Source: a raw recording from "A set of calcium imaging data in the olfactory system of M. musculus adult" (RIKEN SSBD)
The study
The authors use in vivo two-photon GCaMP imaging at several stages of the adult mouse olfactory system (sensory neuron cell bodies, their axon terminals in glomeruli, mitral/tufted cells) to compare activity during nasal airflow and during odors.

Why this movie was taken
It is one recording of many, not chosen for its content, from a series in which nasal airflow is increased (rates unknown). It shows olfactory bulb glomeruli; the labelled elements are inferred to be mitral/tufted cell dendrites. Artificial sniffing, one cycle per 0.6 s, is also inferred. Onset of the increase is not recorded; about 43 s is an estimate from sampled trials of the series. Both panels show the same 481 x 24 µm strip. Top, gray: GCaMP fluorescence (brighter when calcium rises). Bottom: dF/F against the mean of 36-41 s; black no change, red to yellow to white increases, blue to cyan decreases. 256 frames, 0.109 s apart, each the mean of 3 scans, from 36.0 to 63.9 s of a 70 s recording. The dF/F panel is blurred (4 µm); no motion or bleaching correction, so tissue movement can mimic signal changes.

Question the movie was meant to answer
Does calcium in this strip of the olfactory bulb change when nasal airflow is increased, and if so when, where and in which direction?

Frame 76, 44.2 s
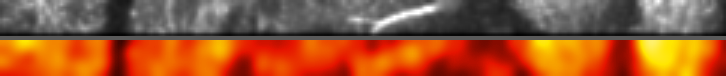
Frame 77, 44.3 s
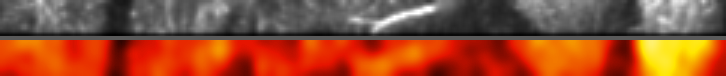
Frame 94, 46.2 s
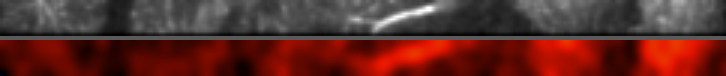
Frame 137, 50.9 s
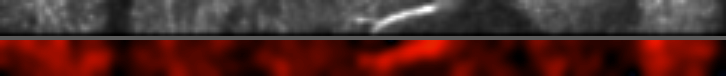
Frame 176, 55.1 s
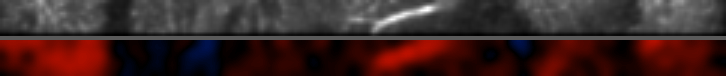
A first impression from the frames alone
The far-end glomerulus fades, then regains strong sniff bursts and holds them for about eight seconds. Seen: far-end burst peaks fall from about 52% to 41, 37 and 23% by about 46 s, and the patch is near baseline at 46.3 s. At 47.2 s it responds again about as strongly as at the 43.4 s onset, and bursts of about 20-26% persist at 50.7-55.0 s. Its neighbor across the gap shows no comparable late maintenance. Simple monotonic adaptation does not give a decline followed by a plateau or partial rebound. Inference: fast depression or feedback inhibition from the initial surge may relax, leaving a less adapting airflow-driven input; intrinsic burst-to-burst variation or changing flow could also do it.

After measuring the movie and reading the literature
One of six patches levels off sooner
When nasal airflow appears to rise, all six measured patches in this strip of mouse olfactory bulb brighten and then fade; one end patch levels off within about three seconds and keeps pulsing with each sniff while the other five fade further, but in this single trial a true fade-and-recovery is not established, and the reported drop to baseline was just the low point of one sniff.

Mitral and tufted cell dendrites are driven by receptor neurons that respond to air movement as well as odor. Here an inferred rise of nasal airflow makes all six measured patches brighten at 43.4 s and pulse once per 0.60 s sniff until an abrupt fall near 55.7 s. The question was whether the left-end patch fades to baseline and then recovers. Repeat trials, a flow record and receptor-terminal imaging would be needed to say why; none is available.

It does not fade to baseline. Frame 95 (46.3 s) is the trough of a cycle whose neighboring peaks are 22-25%, and the adjacent patch reads the same 5%. Nor is the 47.2 s burst as strong as the initial response: frame 69 (43.4 s) is on the rising edge, and the first peaks are 45 and 53%. Peaks fall for about 2.5 s and then stay between 19 and 28% for nine seconds. Between 46 and 48.5 s they gain 3.3%, cycle means 0.8%; the gain is lost by 49 s, and the patch shows contrasts of this size before onset and after offset. Decay to a constant beats decay with recovery (AICc -117.7 against -114.4).

Some measurements favor recovery. The 47 s contrast has p about 0.009 against the fitted curve, post hoc. Sampling a monotone decay as the movie was sampled never gives a rise. After drift removal, peaks climb 1.13±0.42 %/s from 48.7 s. Recovery is therefore possible, not shown.

What stands is narrow: in one trial, 1 of 6 patches stops falling by 46 s while 5 of 5 others lose another 4-9% by 48.5 s, beyond their pre/post contrasts. All eight sub-blocks hold, and lateral shifts are under 0.2 pixel. The plateau as such is not unique: the others also flatten, more slowly, and the bright process keeps nearly as much of its early response (0.44 against 0.50). Much of the late gap to the adjacent patch is baseline: it rests at -13% after offset against -6%, and removing a linear drift leaves a cycle-mean slope gap of 0.33±0.25 %/s, not significant.

The least demanding account is fast, incomplete adaptation that ends sooner in this patch, with slow burst variation on top. Relaxing depression or inhibition is an untested conjecture. Sustained and adapting glomeruli side by side are established for odors (PMC8059884), and airflow alone is known to pattern mitral/tufted firing (PMC3027679). The probable source, Iwata et al. 2017, could not be read. Without repeats the case is ordinary in kind and of low interest.

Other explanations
1) True decline and partial recovery (depression or feedback inhibition relaxing). For: +3.3% peaks after 46 s where a simulated monotone decay sampled like the movie gives -2.3 to -4.5%; drift-corrected late peaks rise 1.13±0.42 %/s. Against: AICc 3.3 worse; rise within the patch's own pre/post contrasts and reversed by 49 s. About 15%.
2) Fluctuating flow, breathing or brain state. For: detrended left means correlate weakly with the process (r 0.54, rank 2 of 16 shifts) and less with the neighbor (0.27); left contrasts also vary without the step. Against: not significant, r -0.26 with the right patch; the 47 s hold is in 1 of 6 patches. About 15% as main cause of the apparent rebound.
3) Slow baseline drift or undershoot. Cycle means settle near -6% left and -13% neighbor after offset. Linear drift removal cuts the left-minus-neighbor slope from 0.84±0.25 to 0.33±0.25 %/s, no longer significant, but left still gains 1.5% from 46 to 48.5 s while the other five lose 2.8-8.5%. So it explains much of the late gap to the neighbor, not the early one. Partial recovery of the undershoot by 62 s argues against bleaching alone.
4) Motion or focus: lateral motion negligible; axial motion not measured, and it would have to affect one patch alone. Under 5%.
5) Sampling phase: fully explains the 46.3 s 'baseline' and the 43.4 s comparison; in simulation it cannot turn a monotone decay into the +3.3%.

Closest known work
Nearest opened: PMC8059884: glutamate and calcium signals of mitral/tufted dendrites over repeated inhalations show sustained, adapting and facilitating responses that differ between glomeruli. Same: diversity of adaptation between glomeruli under repeated sniffs. Differs: odor, not a rise in airflow. Left as new: only that 1 of 6 patches in 1 trial levels off sooner under an inferred airflow rise.
PMC3027679 (opened): in rats, airflow through the nasal cavity gives mitral/tufted cells a respiration-related pattern; units, no glomerular adaptation course in the passages read.
PMC7378796 (opened): sniff-locked calcium in receptor terminals and projection neurons, cites Iwata 2017; no flow step in the passages read.
PMC6597857 (opened): artificial inhalation; clean-air responses in 22 of 231 superficial tufted cells and 0 of 89 mitral cells; inhalations spaced to limit adaptation.
PMC4585128 (opened): 30 s of odor habituates glomerular calcium for minutes, attributed to the periphery; odor and a slower time scale.
PMC8578712 (not opened): circuit versus receptor sources of diverse glutamate drive.

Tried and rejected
Recovery and linear terms: not better than decay to a constant in the left patch, in peaks or cycle means. Shared flow signal in detrended means: weak, not significant. Lateral motion: negligible. Baseline drift: removes the significance of the slope gap to the neighbor in cycle means, not the hold from 46 to 48.5 s. Sampling: simulating the 3-scan averaging and 0.109 s frames at 60 sniff phases gave peak jitter up to 2.5% but never a rise, so about 2.5% of the peak-to-peak variation is sampling. The 4 µm blur affects only the dF/F panel; the gray panel, 'lightly smoothed', shows the same courses. The detector offset and gray scaling change absolute percentages (gray amplitudes are larger), so sizes depend on the display. Starting the slope at 46.9 s shrinks left-minus-other peak slopes to 0.71-1.06 %/s, about 1.6 to 4.4 SE. The fit printing and registration scripts first crashed and were rerun.

